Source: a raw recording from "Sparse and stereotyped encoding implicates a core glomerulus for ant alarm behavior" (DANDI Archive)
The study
The authors image odour-evoked calcium responses in the antennal lobe, the brain's first smell centre, of living clonal raider ants (Ooceraea biroi), and ask how alarm pheromones are represented across glomeruli and how alike this is between individuals.

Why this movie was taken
It is one of many recordings, from the general odorant set; others used alarm pheromones or a paraffin oil control. A 60-day-old worker (ie1-DsRed, ObirOrco-QF2, 15xQUAS-GCaMP6s) received 48% 3-hexanone from 2.3 to 7.3 s. GCaMP6s in olfactory sensory neuron axons brightens as calcium rises. Right antennal lobe, two-photon; up is lateral, right is anterior, though the picture may be rotated or mirrored. Left panel: fluorescence, dim planes brightened. Right panel: largest rise among planes over the first two volumes, black 0% or less to white +522%; falls are not shown, and movement or depth drift can cause speckle, patches or bright edges. Maximum projection of 8 of 33 planes (35-140 µm deep, 15 µm apart), so depth is lost. Sideways movement was cancelled; bleaching was not corrected. 40 volumes, about 1.2 s apart, 0 to 47.18 s; 0.385 µm per pixel. Not chosen for its content; may be uneventful.

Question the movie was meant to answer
Does fluorescence in the antennal lobe change around the 3-hexanone stimulus and, if so, where, when and for how long?

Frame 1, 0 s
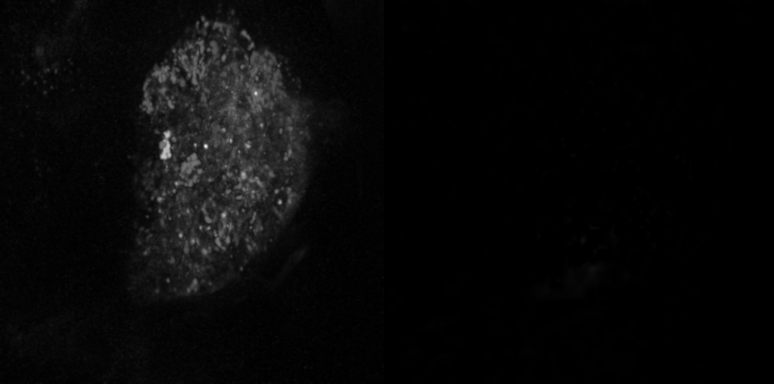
The ant's antennal lobe is at rest, its olfactory sensory neuron axons holding only baseline calcium before any odour arrives. These neurons sit in the antenna, where each typically expresses one odorant receptor together with the co-receptor Orco. Their axons run to the lobe and, as known from other insects, those sharing a receptor converge on the same glomerulus, where they synapse onto projection neurons and local interneurons. Clonal raider ants have roughly 500 glomeruli, so an odour can be encoded by which of many small units become active. Here the Orco driver puts GCaMP6s in the sensory axons, so the signal reports input to the lobe, not projection-neuron output.

Resting GCaMP6s fluorescence outlines the lobe, with brighter granules and clusters that may be axon terminals, uneven expression or autofluorescent deposits; brightness alone does not mean activity. The rise map is almost empty, as it must be because this volume belongs to its own baseline. The faint patch near the presumed medial edge is therefore probably a small fluctuation or movement, though spontaneous firing is possible. In about two seconds 3-hexanone, a small volatile ketone, will test which glomeruli receive receptor-driven input, and how long that input lasts.

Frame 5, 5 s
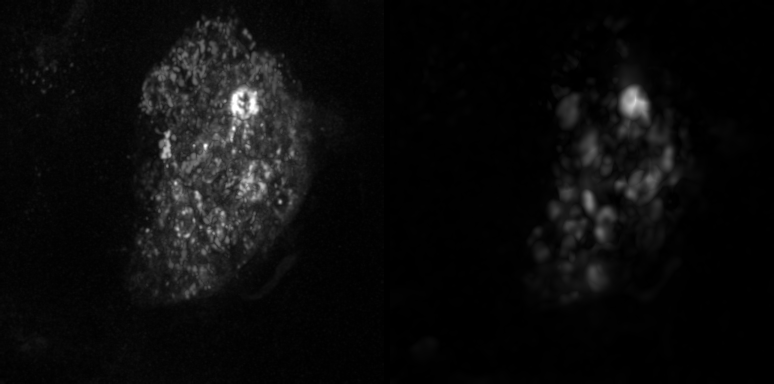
The odour is now driving receptor neurons, and calcium is rising in their axon terminals in many glomeruli at once. The lobe stays near baseline through about 2 s, responds in the first volume well after onset (about 4 s), and strengthens sharply by 5 s with 3-hexanone still flowing. Odour delivery, transduction, spike conduction and GCaMP6s kinetics all fit within that lag.

Input is uneven. One glomerulus toward the presumed lateral-anterior side dominates, while many others through the middle and medial lobe rise more weakly and the lateral cap stays nearly quiet. Neurons expressing its receptor may be especially sensitive to this ketone, but a fractional rise also depends on resting brightness and on which part of a glomerulus is sampled; in another 3-hexanone trial with this ant, a more medial glomerulus rises first. At 48%, weaker-affinity receptors may be recruited too. The leader's bright rim and darker centre fit sensory terminals concentrated in the outer glomerulus, as described in other Hymenoptera.

Some resting granules change appearance at 5 s, so the tissue may have shifted in depth and some faint patches are uncertain, but the dominant glomerulus brightened before that.

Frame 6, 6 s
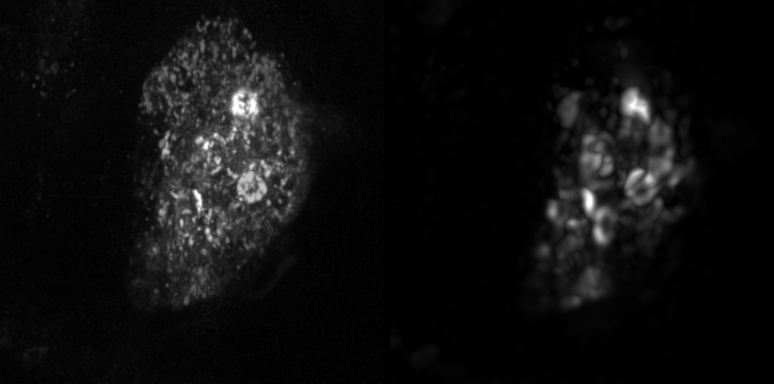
Receptor neurons keep driving the lobe while 3-hexanone flows, and calcium is still building in the middle glomeruli while the first dominant one gains only slightly. That lateral-anterior glomerulus rises by less than a tenth on average since 5 s, though its core now exceeds the top of the rise map, so a plateau cannot be read there. A small elongated unit further medially overtakes it in average fractional rise (about 310% against 250%), and a larger anterior glomerulus nearly doubles its rise and stands out as a ring. A posterior-middle cluster also strengthens, while the lateral cap remains nearly quiet, so the input is still selective.

The slower units may receive neurons with weaker affinity for the ketone, whose sustained firing adds up in slow GCaMP6s. The early leader's smaller gain could reflect receptor adaptation, presynaptic inhibition, indicator saturation or that display ceiling; these frames cannot separate them.

The new ring fits the shell of sensory terminals suggested earlier. Resting granules change again, though, and some small medial patches fade, so a depth shift probably contributes to the sharper outlines and split shapes.

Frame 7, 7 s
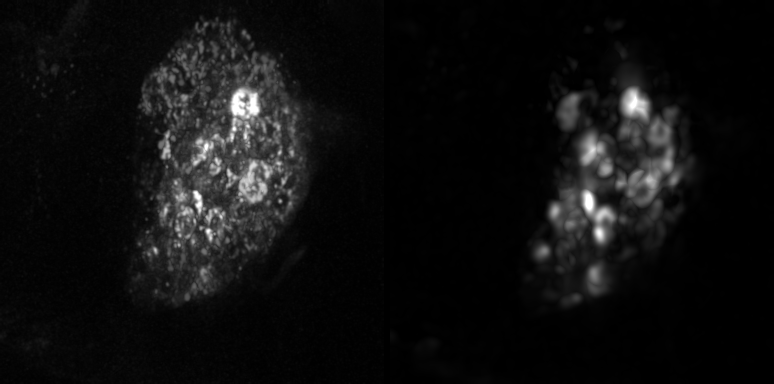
Receptor input is still building through most of the lobe as the 3-hexanone pulse ends (about 7.3 s), including the lateral-anterior leader, whose mean rise gains more than a tenth after its small gain at 6 s. The small elongated glomerulus gains further and stays ahead of the leader in average fractional rise. Its medial neighbour, the posterior-middle cluster and several units near the medial edge also brighten. The large anterior ring is the exception and holds its level, so the pattern is not simply scaled up. The lateral cap remains almost quiet.

The late gain probably reflects continued firing summed by slow GCaMP6s, perhaps in neurons with weaker affinity. The leader's renewed rise shows that adaptation or inhibition had not yet halted its input, though its core is too bright on the map to compare. Altered granules and the ring's softened outline suggest a further depth shift, so the ring's apparent plateau and part of the medial gain are uncertain; the gain spans several separate units, making real input more likely. No shut-off is visible yet.

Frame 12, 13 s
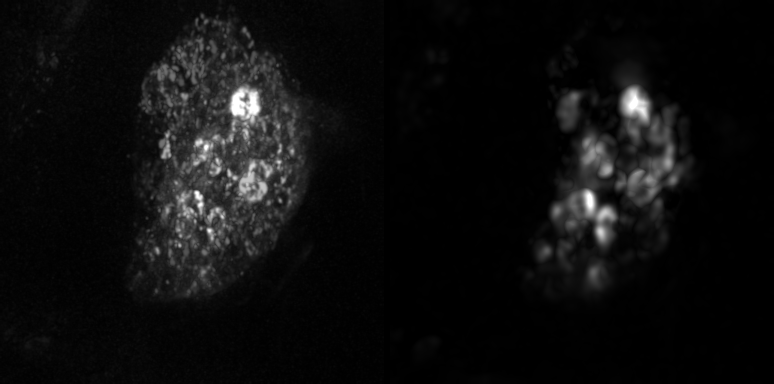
Receptor input has outlasted the odour: the lobe-wide rise stays on a plateau from 7 to 11 s, more than three seconds past the end of 3-hexanone delivery, and then loses about a fifth by 13 s. The lateral-anterior leader keeps climbing to about 10 s and barely declines afterwards; the elongated unit and its medial neighbour stay strong. Many middle, anterior and far-medial units are modestly dimmer by 13 s, so the decline is slow and uneven. The lateral cap remains nearly quiet, so the active set has not spread widely.

GCaMP6s decays slowly, but such sustained signals probably also need continued firing, from odour lingering in the air or antenna or from prolonged receptor activity. Near-saturated indicator or slow calcium clearance could also hide a fall in firing.

The large anterior ring and several medial units alternately strengthen and fade in roughly opposite directions, so depth movement is probably reshaping the pattern as well. A rounded patch just posterior to the elongated unit becomes clearer from 11 s, with the elongated unit along its anterior edge, so the two may belong to one glomerulus. Delayed input is possible, but so is the same movement.

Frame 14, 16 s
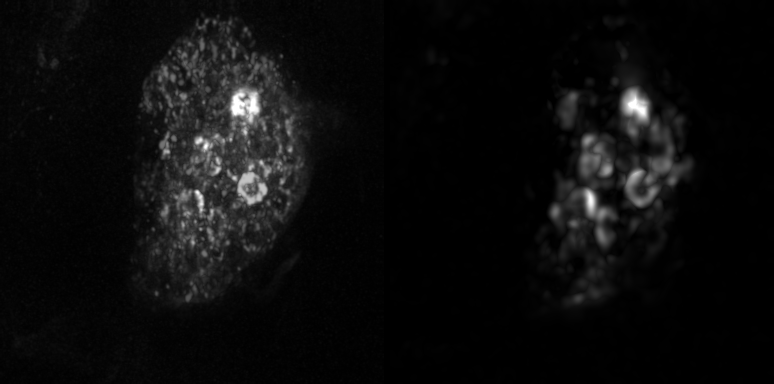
Receptor-driven calcium is now draining from much of the active set, more than eight seconds after 3-hexanone ended, but at different rates in different glomeruli. The lateral-anterior leader, the elongated unit and the posterior-middle cluster lose only about a tenth to a seventh of their rise. By contrast, the lateral-posterior patch and the strip along the anterior side lose about a quarter, the elongated unit's medial neighbour about two fifths, and two small far-medial units, already fading at 15 s, are almost lost by 16 s.

This fits weakly driven receptor neurons falling silent first while high-affinity ones keep responding to lingering odour, though near-saturated GCaMP6s in the strongest glomeruli could hide a similar decline.

The large anterior glomerulus sharpens into a clear ring while its average rise holds steady. Resting granules rearrange at the same time and a thin rise appears along the medial edge, so the tissue probably moved in depth again. That may explain the ring and exaggerate the medial loss, but the fading at 15 s preceded the largest shift.

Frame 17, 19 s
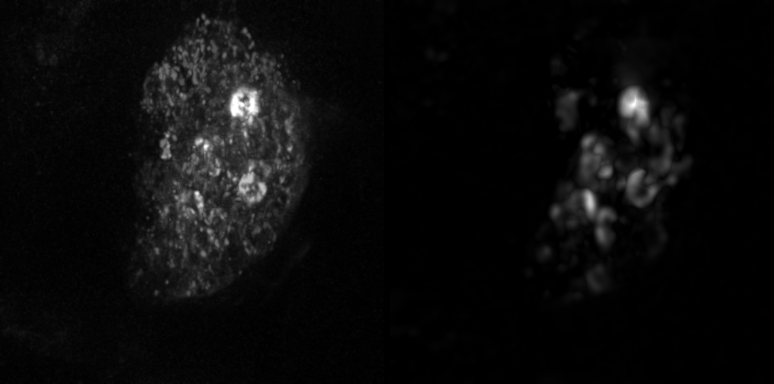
Calcium is now falling across nearly the whole active set, roughly 12 seconds after 3-hexanone ended, including the strongest glomeruli that had been holding out. The lateral-anterior leader stays high through 17 s, then shows its first clear decline by 18 s. The elongated unit, the posterior-middle cluster, the anterior ring and the anterior strip also dim by 19 s. From 18 to 19 s their outlines barely change while most weaken together, so this step is probably real loss of calcium. Receptor firing is likely subsiding as lingering odour clears, with terminals pumping calcium out and slow GCaMP6s trailing behind. The leader's late fall also fits an indicator coming off near-saturation.

Granules rearrange between 17 and 18 s, so part of the leader's and ring's drop may be depth movement. Small far-medial patches reappear at 18 s, then fade, so the far-medial loss I described at 16 s was probably mostly movement rather than receptor neurons falling silent.

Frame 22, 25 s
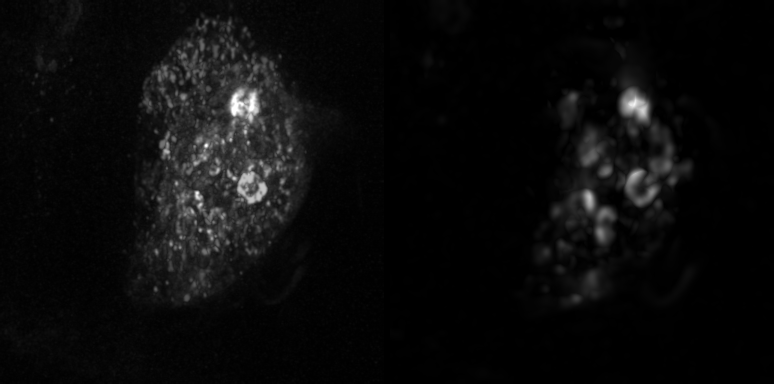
Receptor input to the main glomeruli has nearly stopped falling: almost 18 seconds after 3-hexanone ended, the lateral-anterior leader holds close to its 19 s level, and the elongated unit is only modestly dimmer. The posterior-middle cluster and anterior strip persist without a clear trend, and the lateral cap stays almost quiet, so the odour's spatial pattern survives. A single brief calcium rise should have decayed further by now even with slow GCaMP6s, so some receptor neurons probably still fire, driven by residual ketone or prolonged receptor activity. Slow calcium clearance could contribute.

The anterior ring fades through 23-24 s while the elongated unit's medial neighbour strengthens, then both reverse by 25 s. Granules rearrange too, and a curved rise comes and goes outside the lobe, so this exchange is probably depth movement rather than renewed firing. The lobe-wide decline I called probably real at 19 s has not continued clearly, so movement may have exaggerated it.

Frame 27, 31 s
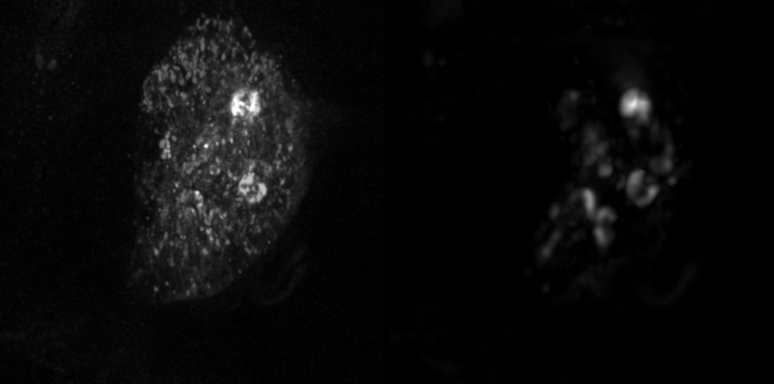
Calcium is draining slowly and unevenly, about 24 seconds after 3-hexanone ended. The lateral-anterior leader remains the strongest, losing roughly a sixth of its mean rise since 25 s. The posterior-middle cluster, which showed no clear trend before, stays strong through 27 s and then dims by 31 s without rebounding, losing about two fifths. The elongated unit and the small lateral-posterior patch also end weaker, while the lateral cap stays nearly quiet. Receptor neurons feeding the leader probably still fire to residual ketone, or clear calcium slowly, while less strongly driven inputs return toward rest.

The anterior ring fades at 27-28 s, returns at 29-30 s and softens again by 31 s, while the elongated unit's medial neighbour roughly does the reverse. Granules rearrange and scattered speckle appears across the lobe at 29-30 s, so this repeated exchange is best explained by the tissue rocking in depth. The elongated unit's hooked shape and the new far-medial streak probably share that cause, and movement may exaggerate the cluster's decline.

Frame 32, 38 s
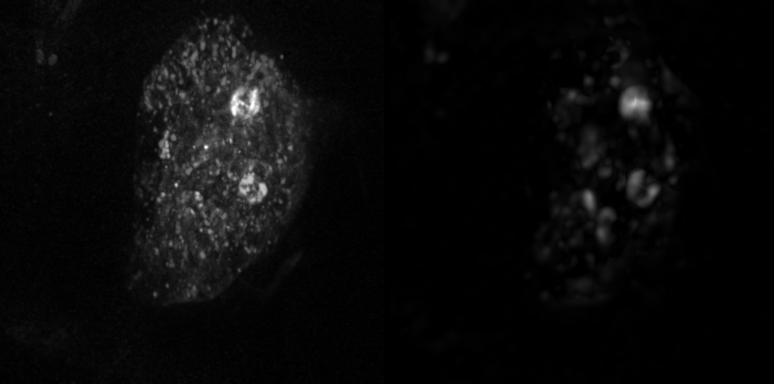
Receptor-driven calcium persists in the same few glomeruli about 30 seconds after 3-hexanone ended, with little steady decay until the last volume. From 31 to 36 s the lateral-anterior leader stays strong and the anterior glomerulus keeps a clear shell, while the lateral cap gains only scattered specks. By 38 s the leader, the shell, the elongated unit and its medial neighbour are all dimmer than at 31 s. Falling input is plausible, as residual ketone clears and terminals extrude calcium, but this step rests on one volume.

Depth movement remains the main rival explanation. Granules rearrange strongly at 36 s, when the shell sharpens and its neighbours break into fragments, then change again at 38 s. The far-medial streak weakens, returns at 35 s and fades again, supporting movement rather than repeated firing. The posterior-middle cluster partly recovers at 33 s before weakening, so the decline I described at 31 s as lacking a rebound was probably partly movement.

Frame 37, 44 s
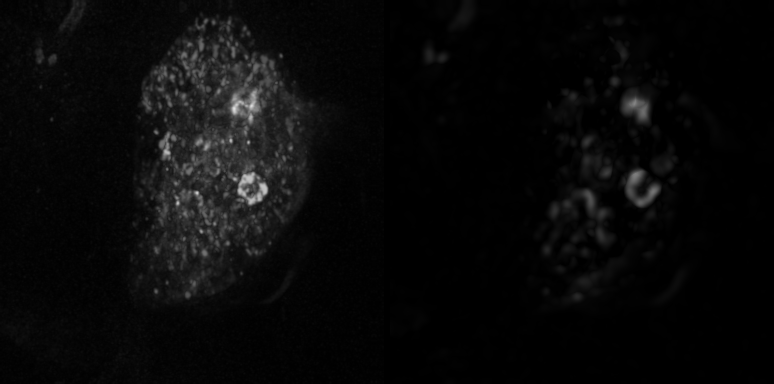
Receptor terminals in the odour's main glomeruli still hold raised calcium about 36 seconds after 3-hexanone ended, although the tail is probably weakening slowly. The lateral-anterior leader is nearly unchanged from 38 to 39 s, then abruptly loses part of its rounded outline at 40 s, while the anterior glomerulus becomes a fuller, brighter shell and the elongated unit takes on a hook. That hook follows the anterior rim of a larger ring of granules visible at 40 s, so the elongated unit may be one side of a rounded glomerulus rather than a separate small one. Granules rearrange and rises appear outside the lobe in the same volume, so this exchange is best explained by a depth shift exposing different parts of each glomerulus.

From 41 to 44 s the outlines are steadier. The leader loses nearly a third of its mean rise, the shell about a tenth, and the hook shows little net change. That fits residual firing tapering off and terminals clearing calcium in the leader, though bleaching or further drift could contribute. The lateral cap remains nearly quiet.

The shell's recovery means the dimming I called plausible falling input at 38 s was, at least there, mostly movement.

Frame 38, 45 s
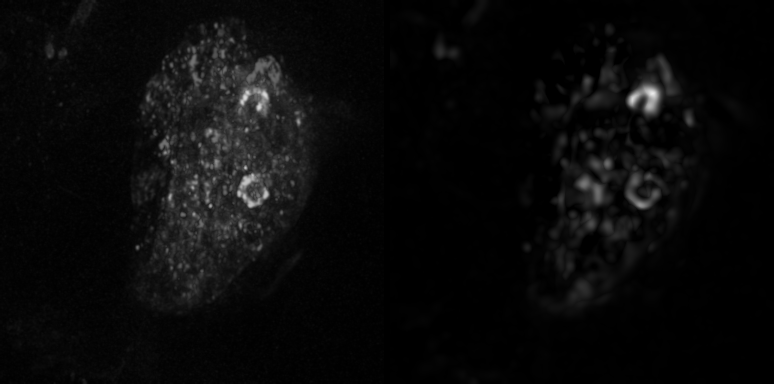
The ant's brain has probably shifted abruptly, so this volume says more about where the receptor terminals lie than about any new input. Within about 1.2 s, the lateral-anterior leader changes from a broken blob to a bright arch around a dark core, the anterior shell thins and weakens slightly, and the hook gives way to separate patches. A clustered structure beside the leader, only a faint band at 44 s, becomes distinct; it is also there before odour in other recordings of this ant, so it is probably resting anatomy. Granules rearrange throughout the lobe, more than at any earlier step, and faint rises scatter even into the quiet lateral cap. With no second odour pulse, movement in depth, perhaps from the ant's muscles, explains this better than renewed firing.

The arch supports terminals lining the leader's rim, and probably means some of them still hold raised calcium more than 37 seconds after 3-hexanone ended, although misalignment with baseline may inflate its rise. The leader's dimming over 40-44 s, which I linked partly to fading input, may therefore have been largely drift.

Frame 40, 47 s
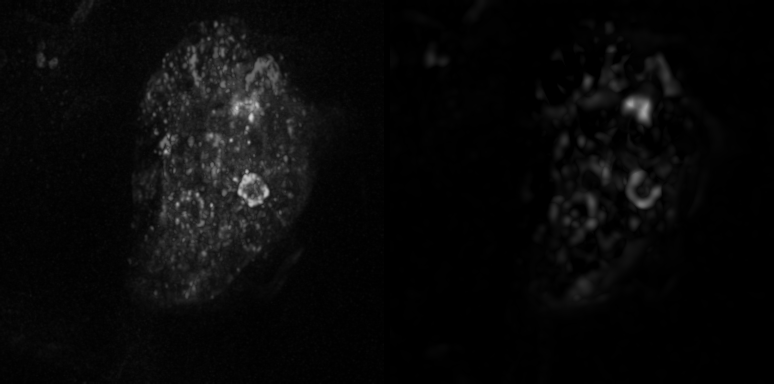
Receptor terminals in the two most persistent glomeruli still hold raised calcium as the recording ends, about 40 seconds after 3-hexanone stopped, so the lobe has not visibly returned to rest. The lateral-anterior leader keeps its arch through 46 s, then dims to a broken corner at 47 s, while the anterior shell changes little in brightness. A large loss in one glomerulus within a single volume, with granules rearranging, again fits depth movement better than a sudden fall in input. The patches medial to the shell also fade, and the posterior-medial ring of granules, seen before at 36 and 40 s, becomes distinct again at 46-47 s. It is probably a glomerulus carried into the sampled planes, not one newly recruited.

Overall, 3-hexanone drove a broad but uneven, long-lasting input that spared most of the lateral cap. Lingering ketone, prolonged firing or slow calcium clearance could sustain it, but movement and uncorrected bleaching make the late time course of any single glomerulus unreliable.

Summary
Olfactory sensory neurons carry odour information from the ant's antenna to glomeruli in the antennal lobe. GCaMP6s in their terminals reports calcium entering with firing, so this is input rather than projection-neuron output. The lobe was near baseline through about 2 s. By about 4 s, 3-hexanone had raised calcium in many middle and medial glomeruli, led by one lateral-anterior unit, and the response strengthened sharply by 5 s. The leader kept rising to about 10 s, while the lobe-wide rise reached a plateau at 7-11 s, outlasting the pulse. It fell to about half its peak by 17-19 s and then declined slowly and irregularly, clearest in the leader and the anterior shell. The lateral cap stayed mostly quiet throughout. Lingering ketone, prolonged firing or slow clearance may sustain the tail. Repeated depth movement, including an abrupt shift at 45 s, reshaped individual glomeruli, so several late rises and falls are probably not changes in input.

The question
Yes, fluorescence changes around the stimulus, and the movie answers this partly. Whether and where are clear: 0-2 s is near baseline, while 4-7 s shows a broad but uneven rise across middle and medial glomeruli, strongest in the lateral-anterior and elongated units, with little in the lateral cap. Onset falls between about 2 and 4 s, limited by 1.2 s volumes. Duration is less certain. Most units remain raised at 13 s and are weaker by 19 s; the leader and anterior shell stay raised through 38 s, and probably to 47 s, when misalignment makes the leader's rise unreliable. The shell is still about twice as bright relative to the quiet cap as it was before the odour, so no return to rest is seen. A second 3-hexanone trial with this ant gives a similarly broad, long response, whereas ethanol in the same solvent gives only a weak one that ends by about 18 s, arguing against solvent or airflow as the main cause. No paraffin oil trial was compared.

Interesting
1. Glomeruli differ in persistence. The leader and anterior shell outlast far-medial and posterior units, perhaps because their receptors bind the ketone tightly or inhibition differs. Receptor axons in flies can also stay active after odour offset (PMC5960692). In 60-day-old raider ants 3-hexanone still activates alarm-sensitive glomeruli, two of which, PGa and PGb, respond more to alarm pheromones with age (PMC11265976); whether these two units are among them is unknown. Confidence is moderate early, low late. Test with alarm pheromones in the same ant, a concentration series, measurement of lingering odour and motion-corrected volumes.

2. This ant responds unusually broadly. That study found broad responses to 48% 3-hexanone frequent in young ants but not in 60-day-old ones, and two other ants of 55 and 60 days compared here rose far less. The lateral cap nevertheless receives little ketone-driven input; it may be tuned to other chemicals, such as less volatile cuticular hydrocarbons, since in ants basiconic sensilla supply a distinct glomerular cluster (PMC12040470). Confidence is moderate for the breadth and the quietness, low for the cause. Test with more ants, a broad odour panel and axon tracing from identified sensilla.

3. The leader and anterior glomerulus have bright rims and darker centres, suggesting that sensory terminals line a shell, with the core perhaps left to other neurites; the elongated unit may likewise be one rim of a larger glomerulus. Confidence is moderate, since the ring shape recurs in other trials of this ant but changes with depth. Test by co-labelling sensory axons, projection neurons and synapses in fixed brains.

